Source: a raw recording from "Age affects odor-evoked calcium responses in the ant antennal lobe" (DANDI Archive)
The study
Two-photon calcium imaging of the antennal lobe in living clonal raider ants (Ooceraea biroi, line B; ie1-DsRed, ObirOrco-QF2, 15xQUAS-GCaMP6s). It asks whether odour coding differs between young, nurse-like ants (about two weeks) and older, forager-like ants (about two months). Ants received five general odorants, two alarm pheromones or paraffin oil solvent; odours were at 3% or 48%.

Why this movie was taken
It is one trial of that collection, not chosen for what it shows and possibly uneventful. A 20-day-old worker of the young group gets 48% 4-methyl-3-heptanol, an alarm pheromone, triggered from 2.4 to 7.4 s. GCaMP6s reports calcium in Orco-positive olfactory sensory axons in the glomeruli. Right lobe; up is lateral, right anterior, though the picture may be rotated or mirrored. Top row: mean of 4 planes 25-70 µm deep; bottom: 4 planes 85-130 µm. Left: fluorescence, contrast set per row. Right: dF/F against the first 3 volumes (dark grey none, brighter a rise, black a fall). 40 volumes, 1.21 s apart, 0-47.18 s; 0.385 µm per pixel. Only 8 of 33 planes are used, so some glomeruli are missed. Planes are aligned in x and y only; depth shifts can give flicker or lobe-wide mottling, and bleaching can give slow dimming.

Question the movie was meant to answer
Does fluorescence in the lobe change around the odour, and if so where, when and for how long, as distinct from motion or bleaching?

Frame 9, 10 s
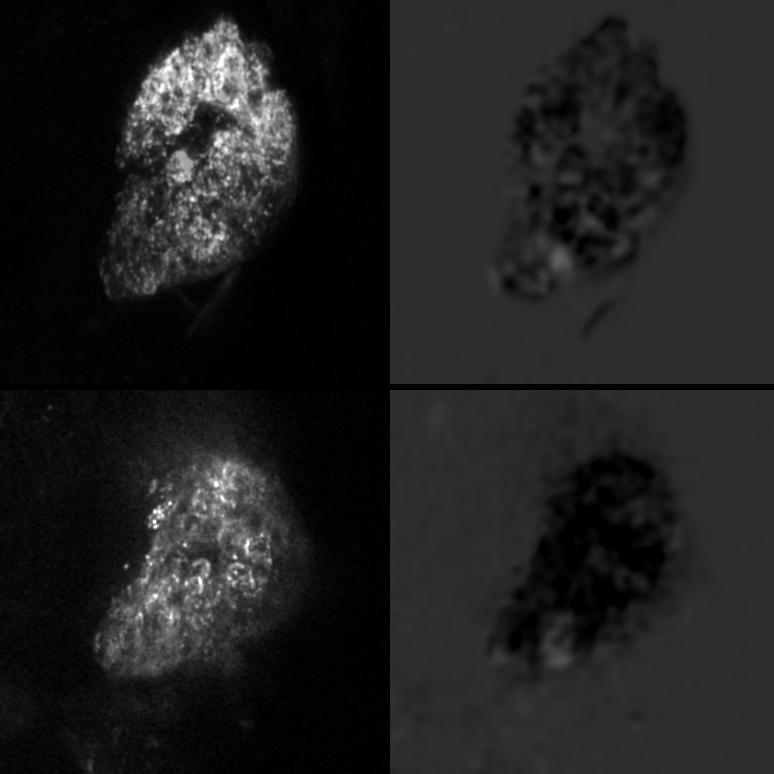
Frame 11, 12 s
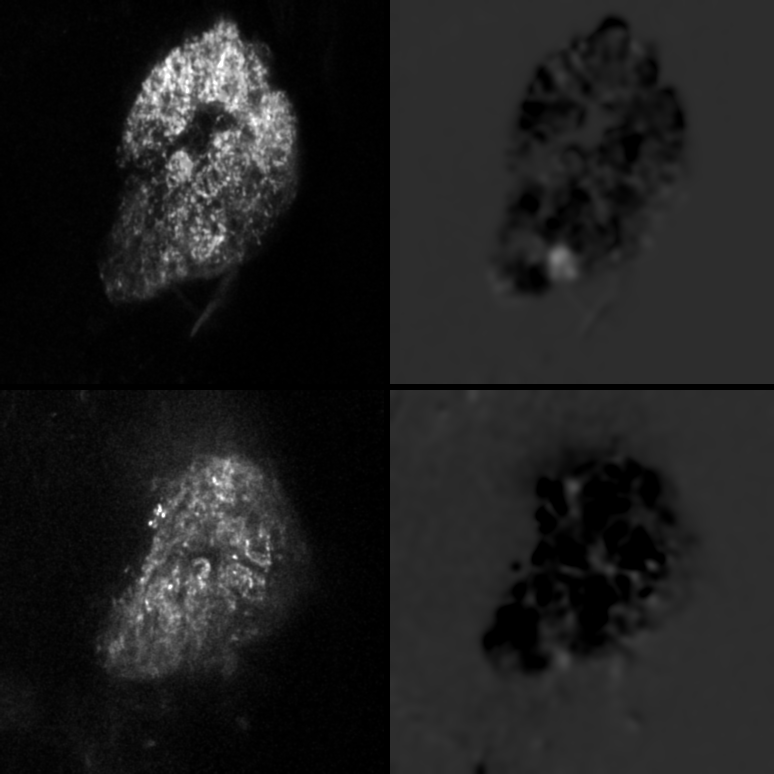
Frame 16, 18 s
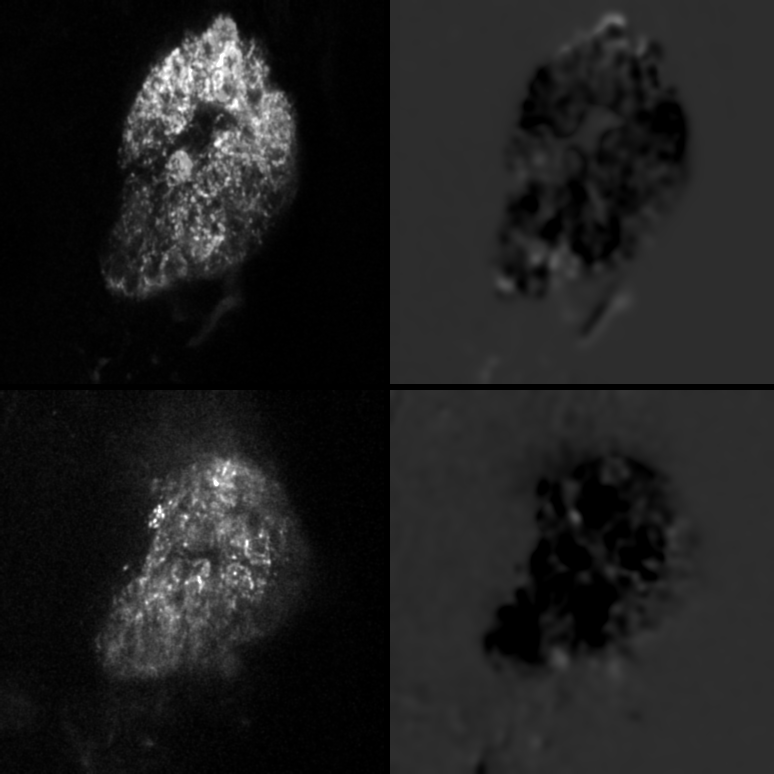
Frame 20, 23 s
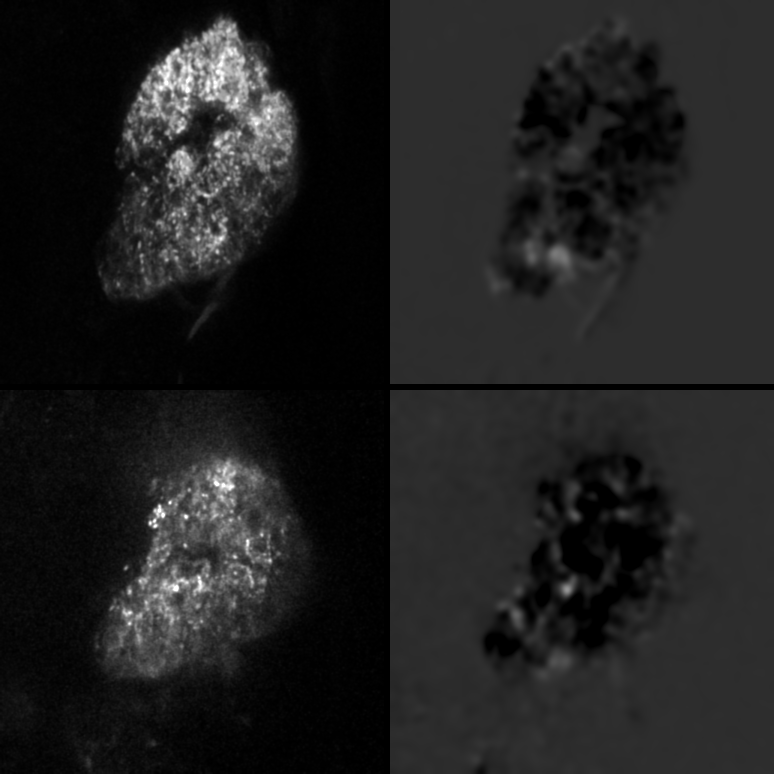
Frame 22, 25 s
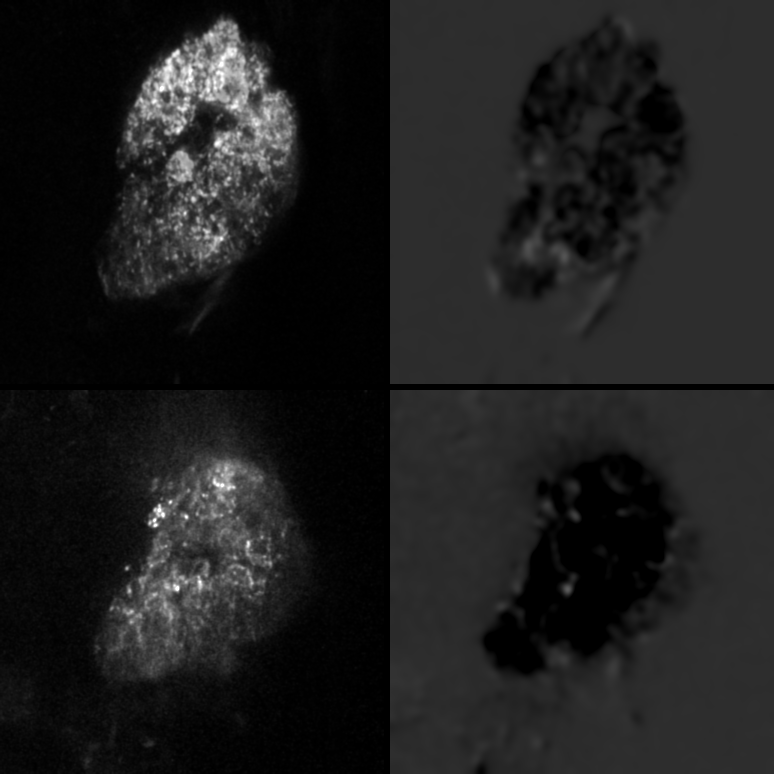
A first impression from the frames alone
One glomerulus-sized territory of sensory axons responds late to the alarm pheromone and stays raised for over 20 s. The frames show a compact rise that is first clear at 10 s, after the 2.4-7.4 s trigger. It is strongest at 13-17 s and fades through about 36 s, while the rest of the lobe falls. GCaMP6s decay alone should not make a signal grow for several seconds after the trigger and then last this long. Lingering odour, slow receptor kinetics, gradual odour build-up or a secondary response to the ant's own alarm state could explain it. The earlier notes found the same place and onset in a second trial of this ant but not in its ethanol trial, which argues against chance motion. The delay remains unexplained.

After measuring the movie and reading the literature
Alarm scent lights one smell centre, late
In one young ant, in both of two trials, a small smell-processing centre brightened several seconds after an alarm scent was switched on and faded over about 20 seconds; the response is real, but a different odour in another ant was about as slow, so the timing needs no special explanation, although its cause was not tested.

What could not be tested comes first. There was no solvent film, no measurement of odour at the antenna, and only 8 of 33 planes, so the cause of the late timing is open.

The antennal lobe is where smell neurons end in small balls called glomeruli, roughly one per receptor type. In this trial one ball at the posterior-medial edge brightens after the alarm pheromone 4-methyl-3-heptanol. It stays flat until about 7 s, rises from about 8 s, roughly doubles relative to its surroundings by 11-17 s, and has fallen to about half by 25-27 s. The strength (+1.00) compares with a maximum of 0.37 at about 75 other positions. A ring-shaped glomerulus can be seen brightening in the raw fluorescence. The films average four planes, so I asked whether shifts or mixing of depths could produce the rise; they predict a small fall. Motion does explain the dip at 18 s.

The response appears in 2 of 2 pheromone trials of this ant and 0 of 1 ethanol trials. Of two other ants given the pheromone, one has a similar spot, though in deeper planes, and one does not show it there. The claim is therefore about one ant, with a possible counterpart in a second.

Why so late and long? Isopropanol in a different ant is about as slow: 78 of 96 patches of the lobe reach half their height no earlier than 9.7 s, and the median patch takes until 30-37 s to fall by half. A slow rise and long tail are not peculiar to this glomerulus. The Methods mention a 3 s delay in redirecting the air and take the peak as frames 9-14, or 9.7-15.7 s. In moths, earlier reports of sustained pheromone responses were traced largely to odour sticking to the delivery device. A slow calcium dye adds to this (established knowledge). I infer that these factors, with ordinary sensitivity differences, account for most of the timing.

Some measurements point the other way. The median isopropanol patch crosses threshold at 6-7 s, this glomerulus at 9.7 s by the same rule, so it is at the late end. In ant 5715 two spots start 2 s or more apart in one trial. Odour, ant and response strength differ in the first comparison, and the second rests on one trial with focus drift. Receptor-specific kinetics remain possible; prolonged calcium signals in fly smell axons are known.

The source paper reports sparse, reliable responses to this pheromone in six glomeruli, and its captions say their time courses are plotted. I could not view the figures or name this glomerulus. It is a real but expected response.

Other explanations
1. Motion, focus or bleaching: 0.03. Against: 2 of 2 trials; spatial null; the depth/shift prediction has the wrong sign. For: the 18 s dip is motion, and only baseline-plane mixing was modelled; planes between the 8 shown were not available.
2. Slow receptor or neuron kinetics in this glomerulus as the main cause of the timing: 0.15. For: late end of the isopropanol tile range; two spots in ant 5715 differ, fitted 5.6 versus 7.8 s, threshold rule 7.3 versus 12.1 s. Against: a less sensitive glomerulus on a slow odour ramp looks the same; the 5715 spots are 1 trial, small, and near moving bright structures. Not separable here.
3. Secondary response to the ant's own alarm state: 0.03. No test possible. Against: the signal is in sensory axons and no later than many isopropanol tiles.
4. Clean-air or contamination response: 0.03. Against: 0 of 1 ethanol trials. No paraffin-oil film, and no clear ethanol response elsewhere confirms delivery in that trial, so the negative is weaker than it looks.

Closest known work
Nearest: PMC11265976 (opened), same data, odour, age and kind of response; it does not discuss this latency. Nothing firmly new is left beyond an onset number for one ant.
PMC11449909 (passages opened): moth and fly pheromone neurons; previously reported sustained responses are largely attributed to odour adsorbing to the device, though some late activity remained and was thought physiological; electrical recordings, other species.
PMC5960692 (passages opened): Drosophila sensory axon calcium shows on, off and prolonged odour-specific responses with near-square odour pulses; supports a physiological share.
PMC2841603 (passages opened): Camponotus projection neurons; some peaks several hundred ms after a 1 s odour and return over several seconds; shorter, second-order cells.
PMC3499765 (passages opened): receptor-type-dependent kinetics, sub-second.
Hart et al. 2023 (ref. 18) was not in the open collection and may plot the same kinetics.

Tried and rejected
An early spot in the lower planes of trial 2 (y87,x235; from about 5 s) would have been a fast glomerulus in the same ant but is absent at the registered place in trial 1. Patches that step up and stay (other6_1 at 132,200; other4_1 at 176,128) resemble focus shifts. Onset values depend on method by 1-4 s, so I do not rely on a small lag between odours; an earlier reading that isopropanol leads by 1-2 s is kept only as a tendency in medians. The ethanol ring-normalised trace drifts to 0.1-0.33 between 10 and 30 s, without a peak; its window mean of 0.14 lies inside the null (max 0.27). The deeper spot in ant 9312 was not assumed to be the same glomerulus.

